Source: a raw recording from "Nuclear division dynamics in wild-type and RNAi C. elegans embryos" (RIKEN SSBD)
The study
A collection of 3D time-lapse recordings of early C. elegans embryos, either wild type (N2) or with one gene silenced by RNAi, made to measure nuclear division dynamics.

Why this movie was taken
It is one recording of many, not chosen for what it shows, and may be uneventful. It is one of two listed recordings of embryos after RNAi of mdh-1 (F20H11.3); four wild-type recordings are listed alongside. Imaging is label-free DIC: there is no fluorescent marker, and grey levels reflect optical relief, not the amount of any molecule. The six panels are six focal planes of the same embryo, 3.5 µm apart, in reading order (left to right, top row first), so a nucleus can pass from one panel to the next. Scale 0.158 µm per pixel. There are 180 frames, 40 s apart, from 0 to 119.3 min; time zero is the start of recording, and time since fertilisation is not recorded. Anterior is not marked. Each frame was shrunk and divided by its median brightness, so overall brightness changes over time cannot be interpreted. 22 frames are missing and appear black; these are gaps in the copy, not events.

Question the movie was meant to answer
When and where do nuclei divide in an early embryo after RNAi of mdh-1, and does this differ from wild type?

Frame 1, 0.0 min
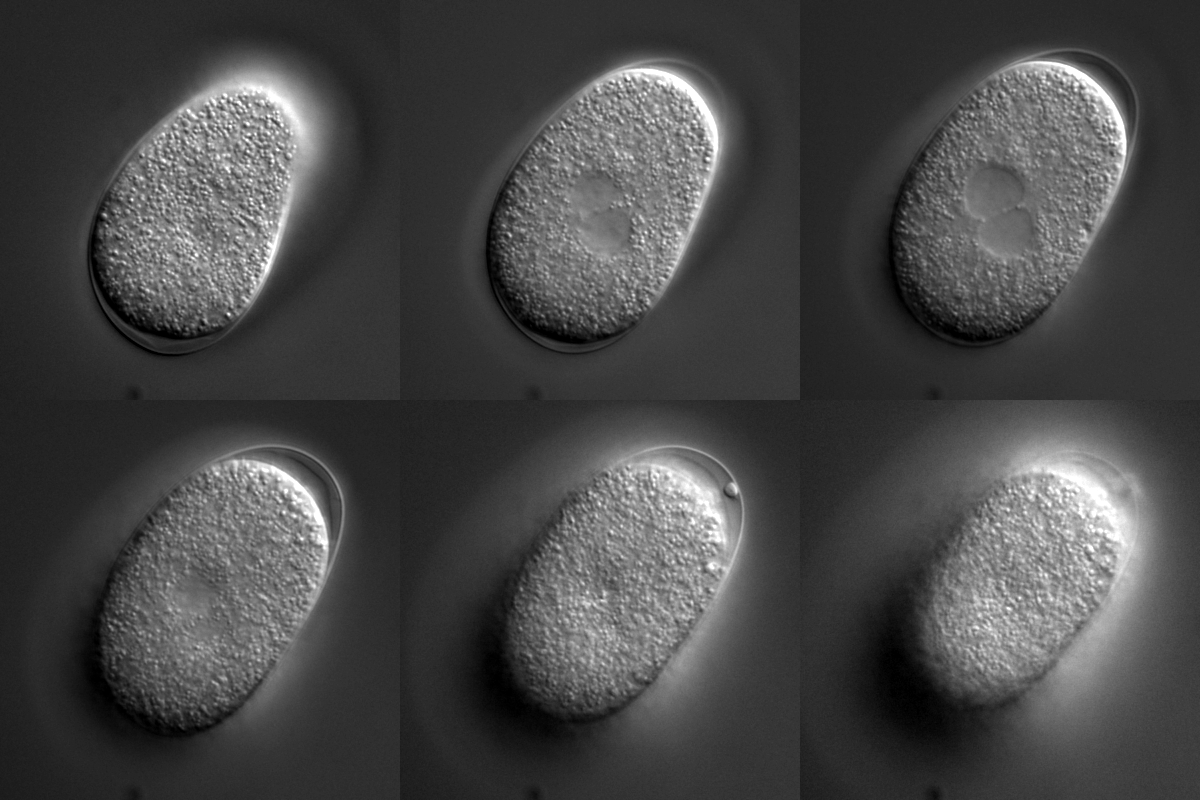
This is a one-cell C. elegans embryo inside its eggshell, a cell that divides on maternally supplied proteins, RNA and yolk. Normally, the egg and sperm pronuclei meet, and sperm-derived centrosomes nucleate microtubules that move the pair to the cell centre and turn it onto the long axis. PAR polarity then biases the pulling on the spindle, so the first division gives a larger AB and a smaller P1 cell, which divide out of step. RNAi of mdh-1 should deplete a malate dehydrogenase (F20H11.3, probably the mitochondrial, TCA-cycle form), testing whether reduced metabolism alters when and where nuclei divide. How complete the knockdown is cannot be seen.

The zygote is now late in its first prophase, before nuclear envelope breakdown: two large, smooth pronuclei, which exclude yolk granules, press together near the cell centre with their boundary still distinct. Fertilisation, meiosis and pronuclear migration are therefore probably finished. The line joining the pronuclei lies oblique to the long axis, so rotation may be incomplete, though the centrosomes are not clearly resolved. A small round body in the space under the shell at one end is probably a polar body, suggesting but not proving that end is anterior. Nothing yet looks abnormal.

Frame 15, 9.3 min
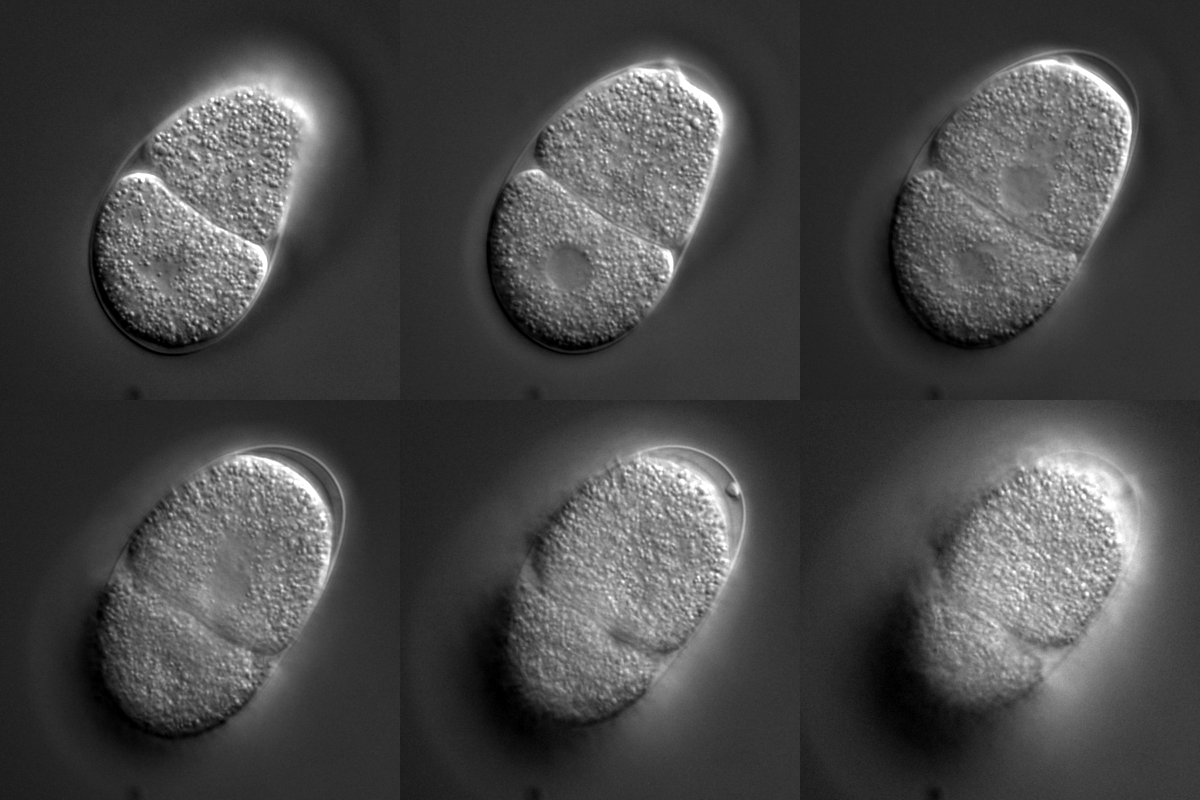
The embryo completes its first mitosis and cytokinesis, so two daughter cells now share the shell, each in interphase. By 0.7 min the pronuclear pair has turned so that its joining line lies more nearly across the long axis, which suggests the centrosomes at their junction are being brought onto that axis. By 1.3 min the pronuclear outlines have dissolved into one clear, granule-poor zone, marking envelope breakdown and probably spindle assembly. By 4.7 min clear regions lie apart along the long axis, so the spindle has evidently aligned and elongated. A furrow has cut in on one side, and by 5.3 min the opposite side follows. This contraction, probably driven by a RhoA-controlled actomyosin ring, closes earlier in some focal planes than others. By 8.0 min a full boundary separates the cells and round nuclei have re-formed, and they are clearer at 9.3 min.

The nuclei sit at different depths, so the division axis is tilted. Across all planes, the polar-body-side cell looks larger, supporting its identity as anterior AB and the other as P1, with PAR-dependent asymmetry intact. In wild type this sequence takes similarly few minutes, so no marked delay is evident here.

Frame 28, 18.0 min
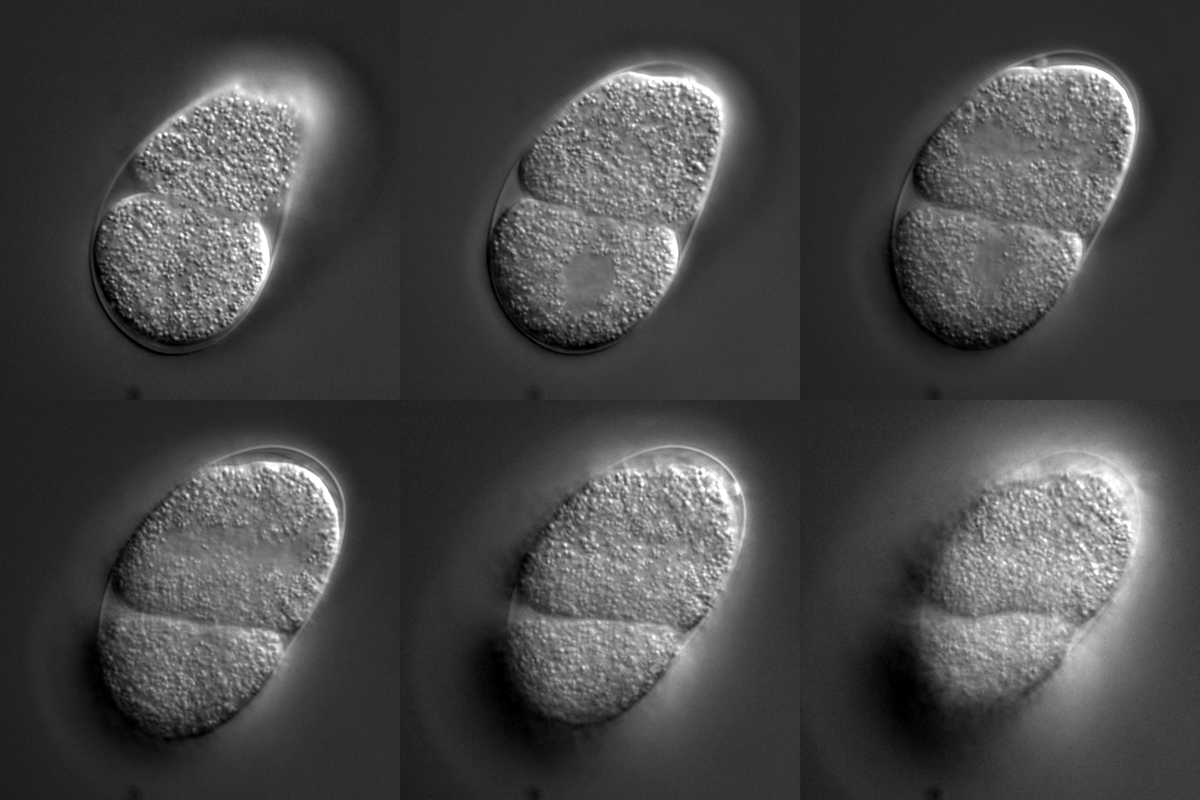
AB now enters mitosis ahead of P1, so the two sisters are no longer in step. AB's nucleus is still round and sharp at 14.7 min, softens by 16.0 and shrinks to an ill-defined clearing by 16.7, which brackets envelope breakdown. P1's nucleus stays large and well defined to 16.7 min. By 18.0 min AB holds a long granule-poor band across its width, probably an elongating anaphase spindle, with no clear furrow yet. P1's clear zone has become angular with softer edges, suggesting its own envelope is just breaking down.

AB's spindle first appears at 17.3 min nearly at right angles to the long axis and parallel to the AB–P1 boundary, the transverse orientation expected in wild type. Within 0.7 min spindle and boundary swing together by about 30°, as AB broadens. In wild type, chiral counter-rotating flows of the actomyosin cortex skew AB's spindle during division (PMC7394549), and this swing could be the same process, though spindle elongation in a cell confined by the shell could also turn it.

In wild type, P1 lags through PAR-dependent differences in size and cell-cycle regulators; that order survives here.

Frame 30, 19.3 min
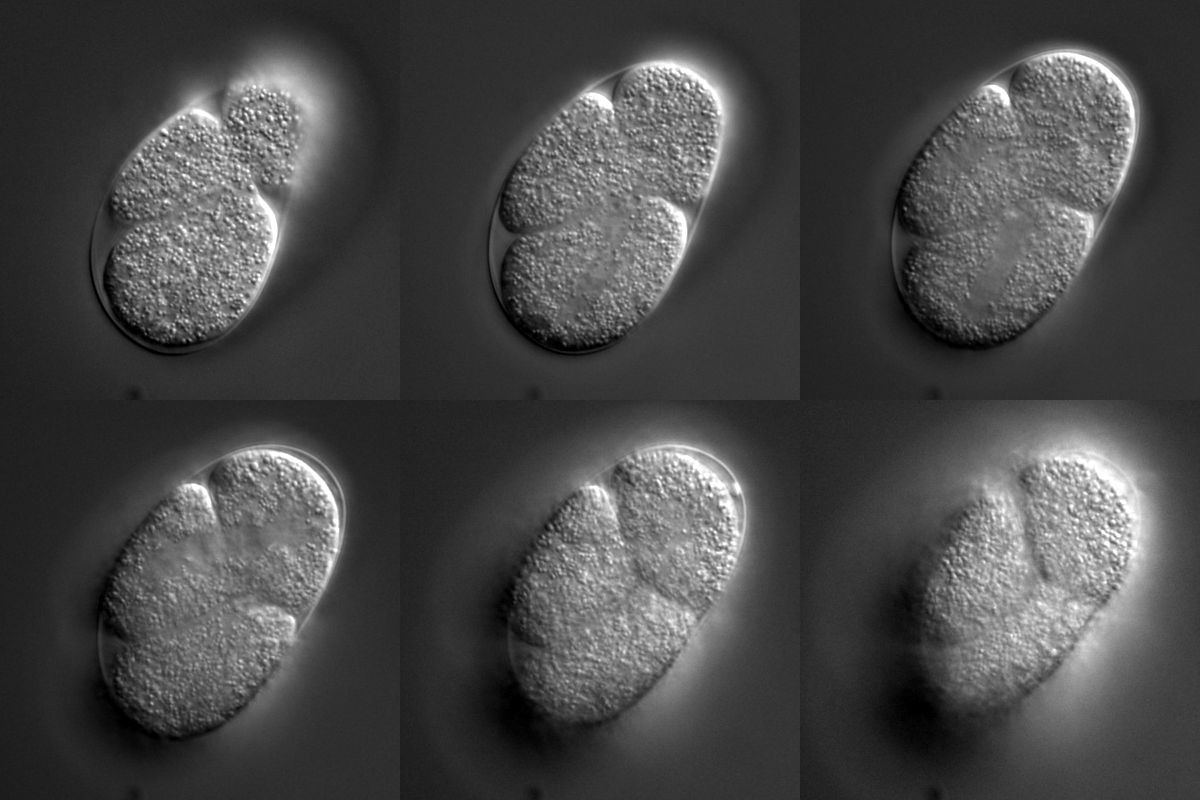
AB is now in cytokinesis, while P1 has entered mitosis behind it. Within 1.3 min a furrow has cut into AB from its outer surface across the spindle. In the deepest planes a boundary already separates the two daughters, whereas in middle planes the cleft is partial and granule-poor cytoplasm still extends between them. The ring is therefore closing unevenly, probably as actomyosin contraction advances faster from one side.

P1's round nucleus has gone, confirming envelope breakdown. Its clear zone is now elongated roughly along the embryo's long axis, probably a metaphase or early anaphase spindle, with no furrow yet. In wild type, the P1 centrosome–nucleus complex rotates through dynein-dependent cortical pulling; rotation itself was not resolved here.

AB's division axis keeps turning, by roughly another 20° since 18.0 min, so it now lies only about 50° from P1's rather than at right angles to it. This leaves AB's daughters staggered, one nearer the presumed anterior end, toward ABa and ABp positions. Chiral cortical flow, confinement by the shell, or both could produce the skew. P1 lags by only a few minutes, so timing and orientation still resemble wild type.

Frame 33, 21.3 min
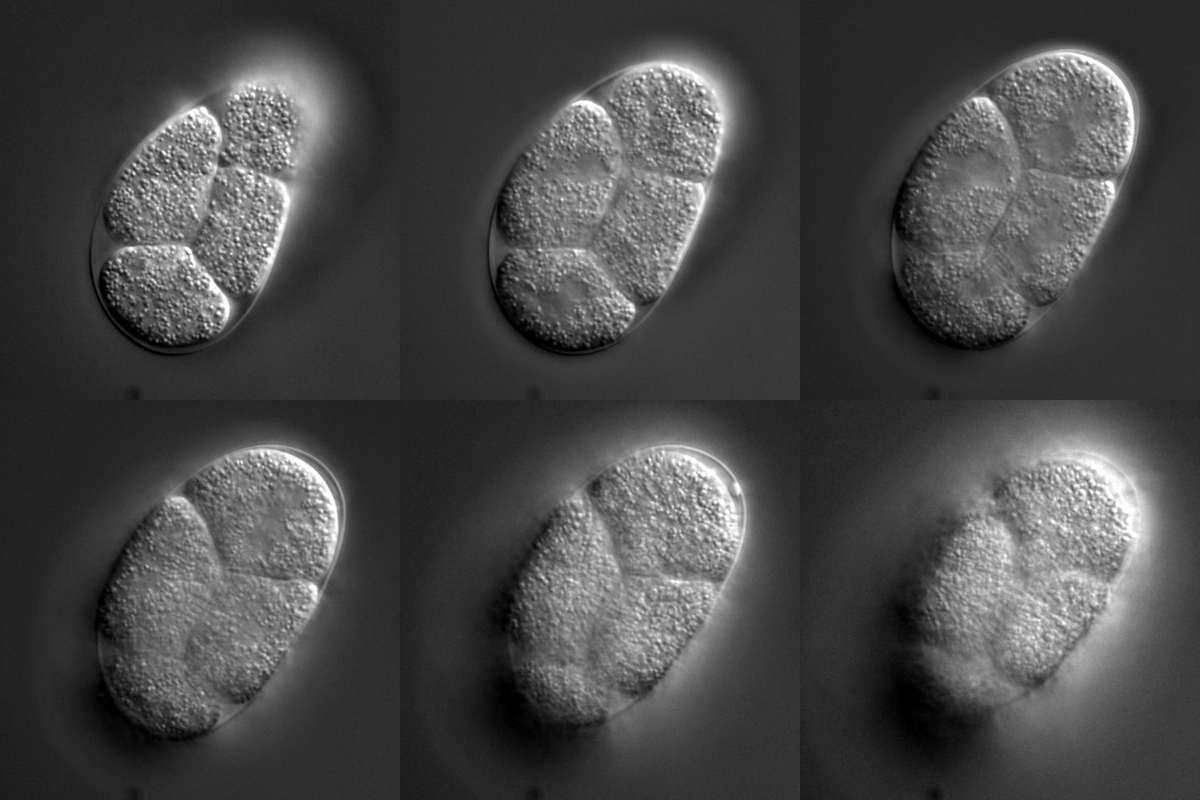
P1 divides about two minutes after AB, bringing the embryo to the four-cell stage. At 20.0 min AB's cleft has deepened, while P1 is still undivided. By 20.7 min a boundary crosses P1 in the uppermost plane, and by 21.3 min it separates an inner cell, EMS, from a smaller-looking cell at the presumed posterior end, P2. The blurred deepest planes cannot confirm that closure is complete throughout. Granule-poor areas now reappear in the daughters, probably nuclei re-forming after mitosis.

As P1's spindle elongates along the embryo's length and its cytoplasm is pinched, EMS wedges against ABa and ABp. The cells settle into a diamond, with P2 touching ABp and EMS but apparently not ABa. In wild type these contacts matter: P2 signals to ABp through Notch and to EMS through Wnt, giving sisters different fates. The signals are invisible here, but the geometry they need has formed, with no obvious defect in division order or orientation.

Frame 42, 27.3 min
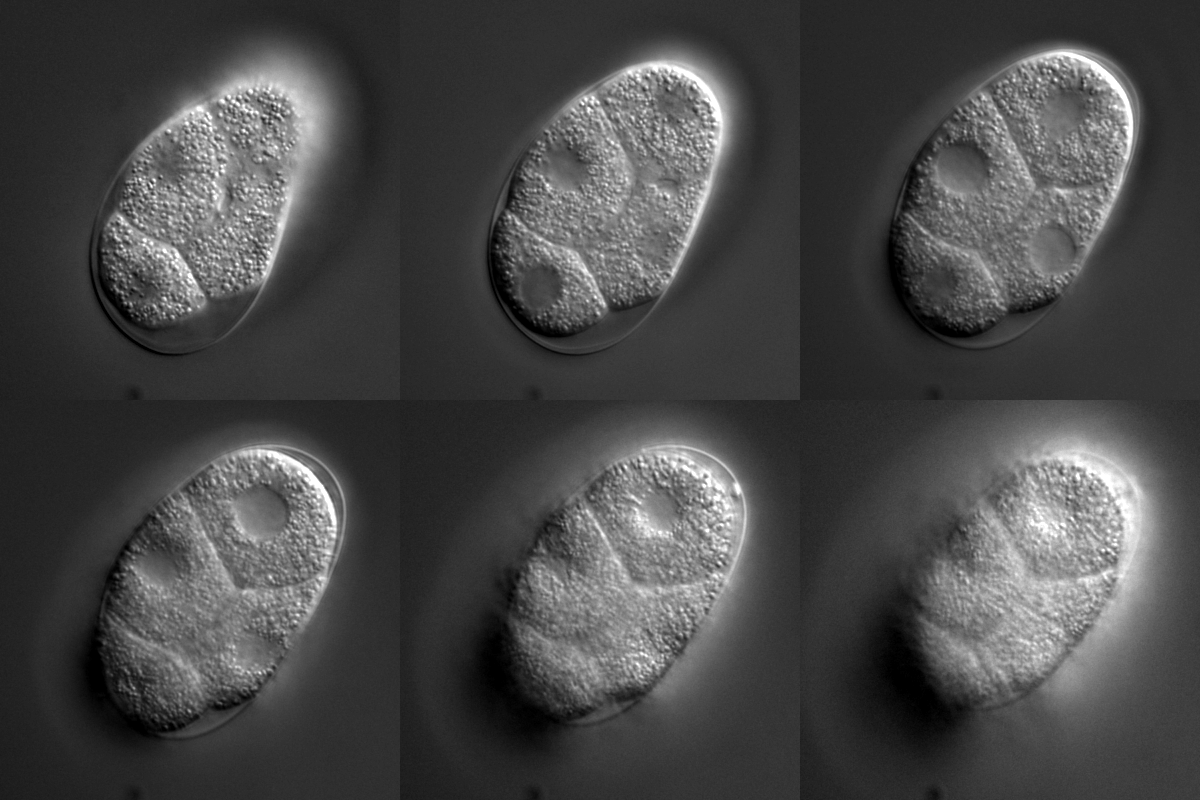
All four cells are now in interphase and rebuild and enlarge their nuclei before the next mitosis. At 22.7 min the nuclei are small, faint clearings. By 25.3 to 27.3 min they are smooth, round, granule-free compartments, as expected when envelopes seal, chromatin decondenses and nuclear import swells them. They lie at different depths: ABa's is deepest and P2's is among the shallowest, so the diamond is tilted. P2's nucleus looks somewhat smaller, in keeping with its smaller cell. No envelope has broken down, so the next AB-lineage division has not begun.

The cells also repack. The boundary between P2 and its neighbour becomes oblique, other contacts flatten, and between 25.3 and 27.3 min a gap opens under the shell beside P2. The cells probably relax after cytokinesis, while cadherin-based adhesion and cortical tension draw them together, though a tilt or shift of the whole cluster could contribute. Nuclear re-formation shows no obvious effect of mdh-1 RNAi.

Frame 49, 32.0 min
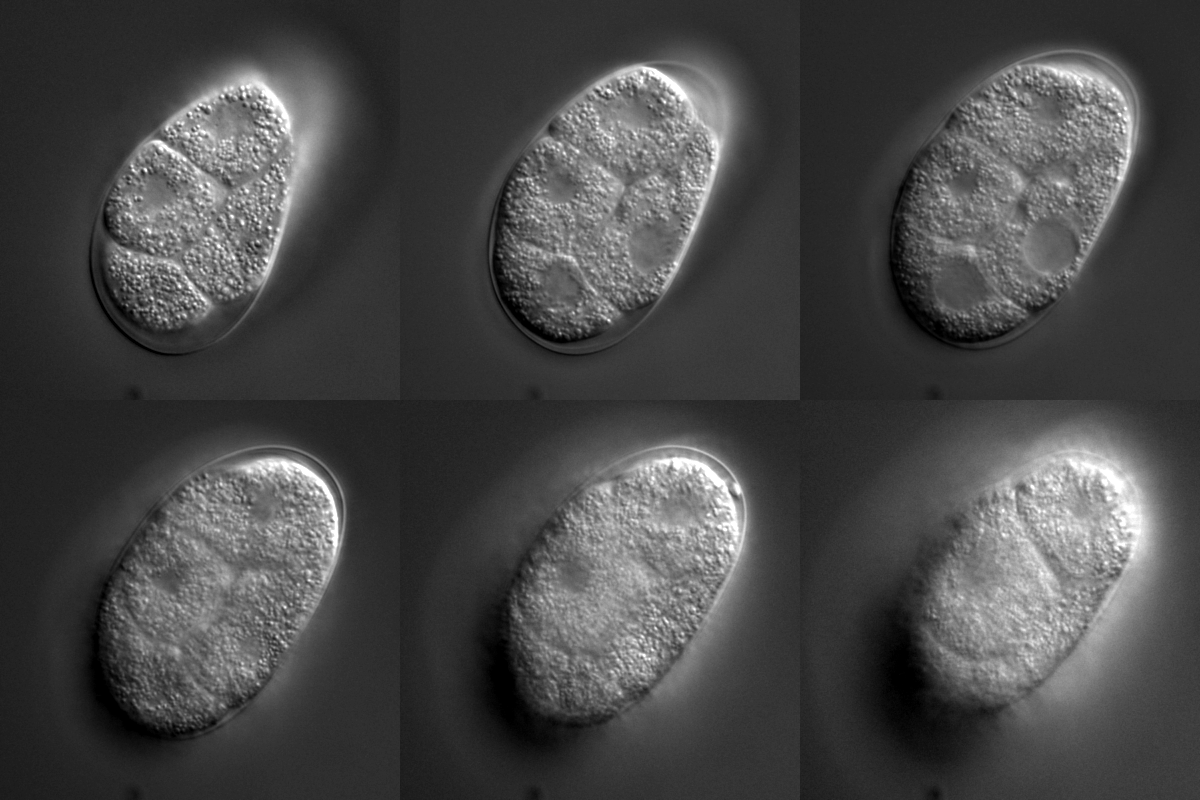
ABa and ABp now divide together while EMS and P2 remain in interphase or prophase, so lineage asynchrony persists into this round. Both AB nuclei stay distinct at 28.7 min, soften at 29.3 and have lost their outlines by 30.7, bracketing envelope breakdown. EMS and P2 keep large, smooth nuclei at 32.0 min.

By 32.0 min, both AB cells contain clear zones in shallow and deep planes, suggesting anaphase spindles elongated largely through the depth of the embryo, as in wild type, where these divisions set up left–right pairs. Their cleavage planes lie nearly parallel to the focal planes, so furrow closure cannot be judged. Nearly simultaneous division is expected of sisters with similar inherited cell-cycle regulators.

Between 31.3 and 32.0 min, boundaries shift sharply, and P2's nucleus becomes clearest one plane deeper. Elongating AB cells probably push their neighbours, though rolling within the shell could contribute. About 14 minutes separate successive AB-lineage anaphases, with no obvious mdh-1 RNAi delay.

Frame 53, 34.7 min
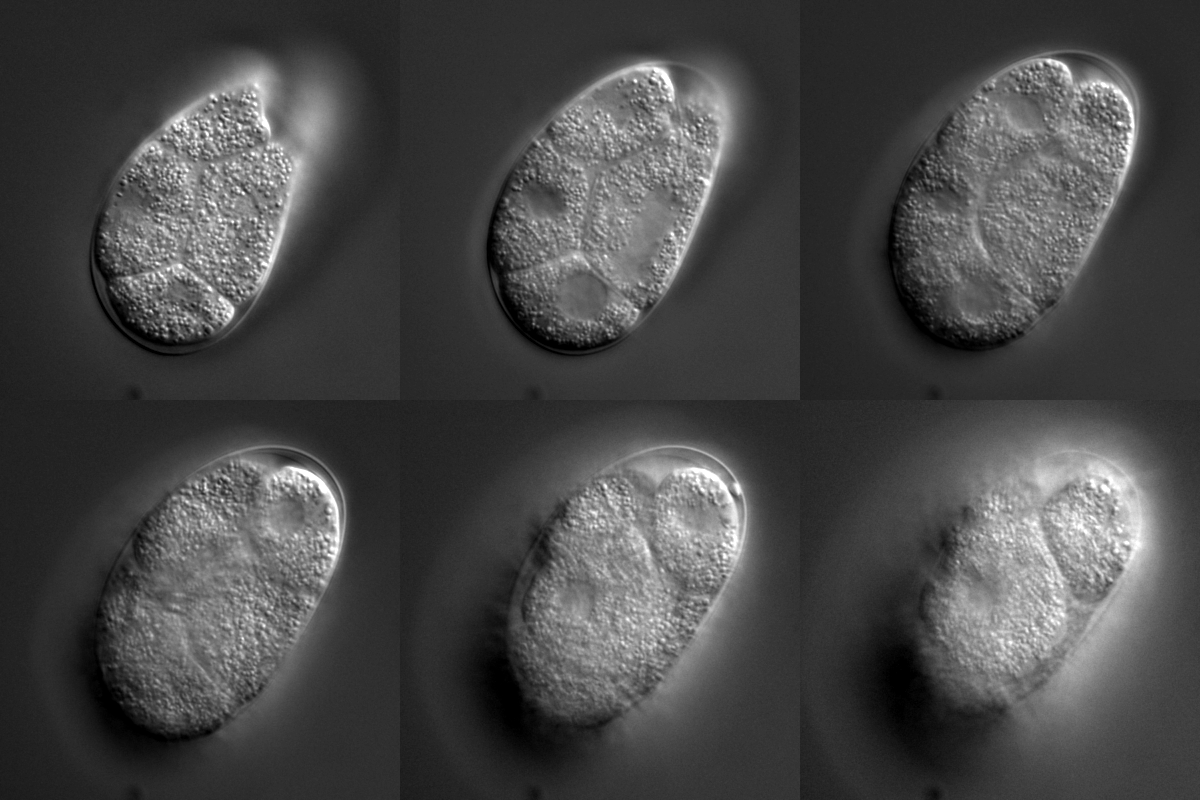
ABa and ABp finish cytokinesis, bringing the embryo to the six-cell stage, and EMS enters mitosis behind them. From 32.7 to 33.3 min a cleft cuts in at the presumed anterior end between the two ABa daughters, confirming their division through the depth. At 34.7 min small round clearings in the AB daughters, at different depths, suggest nuclei re-forming. ABp's furrow is harder to judge. The deeper ABa daughter lies nearer the EMS side than its sister, a skew resembling the wild-type chiral shift, though viewing direction is needed to confirm its handedness.

EMS's nucleus is distinct at 32.7 min, blurs at 33.3 and gives way to a clear zone lengthening along the long axis by 34.7, probably a metaphase or early anaphase spindle; no furrow is visible. In wild type, P2's Wnt and MES-1/SRC-1 signals help align it this way.

P2 keeps a round nucleus, so the order AB daughters, EMS, P2 holds, with no obvious mdh-1 RNAi defect.

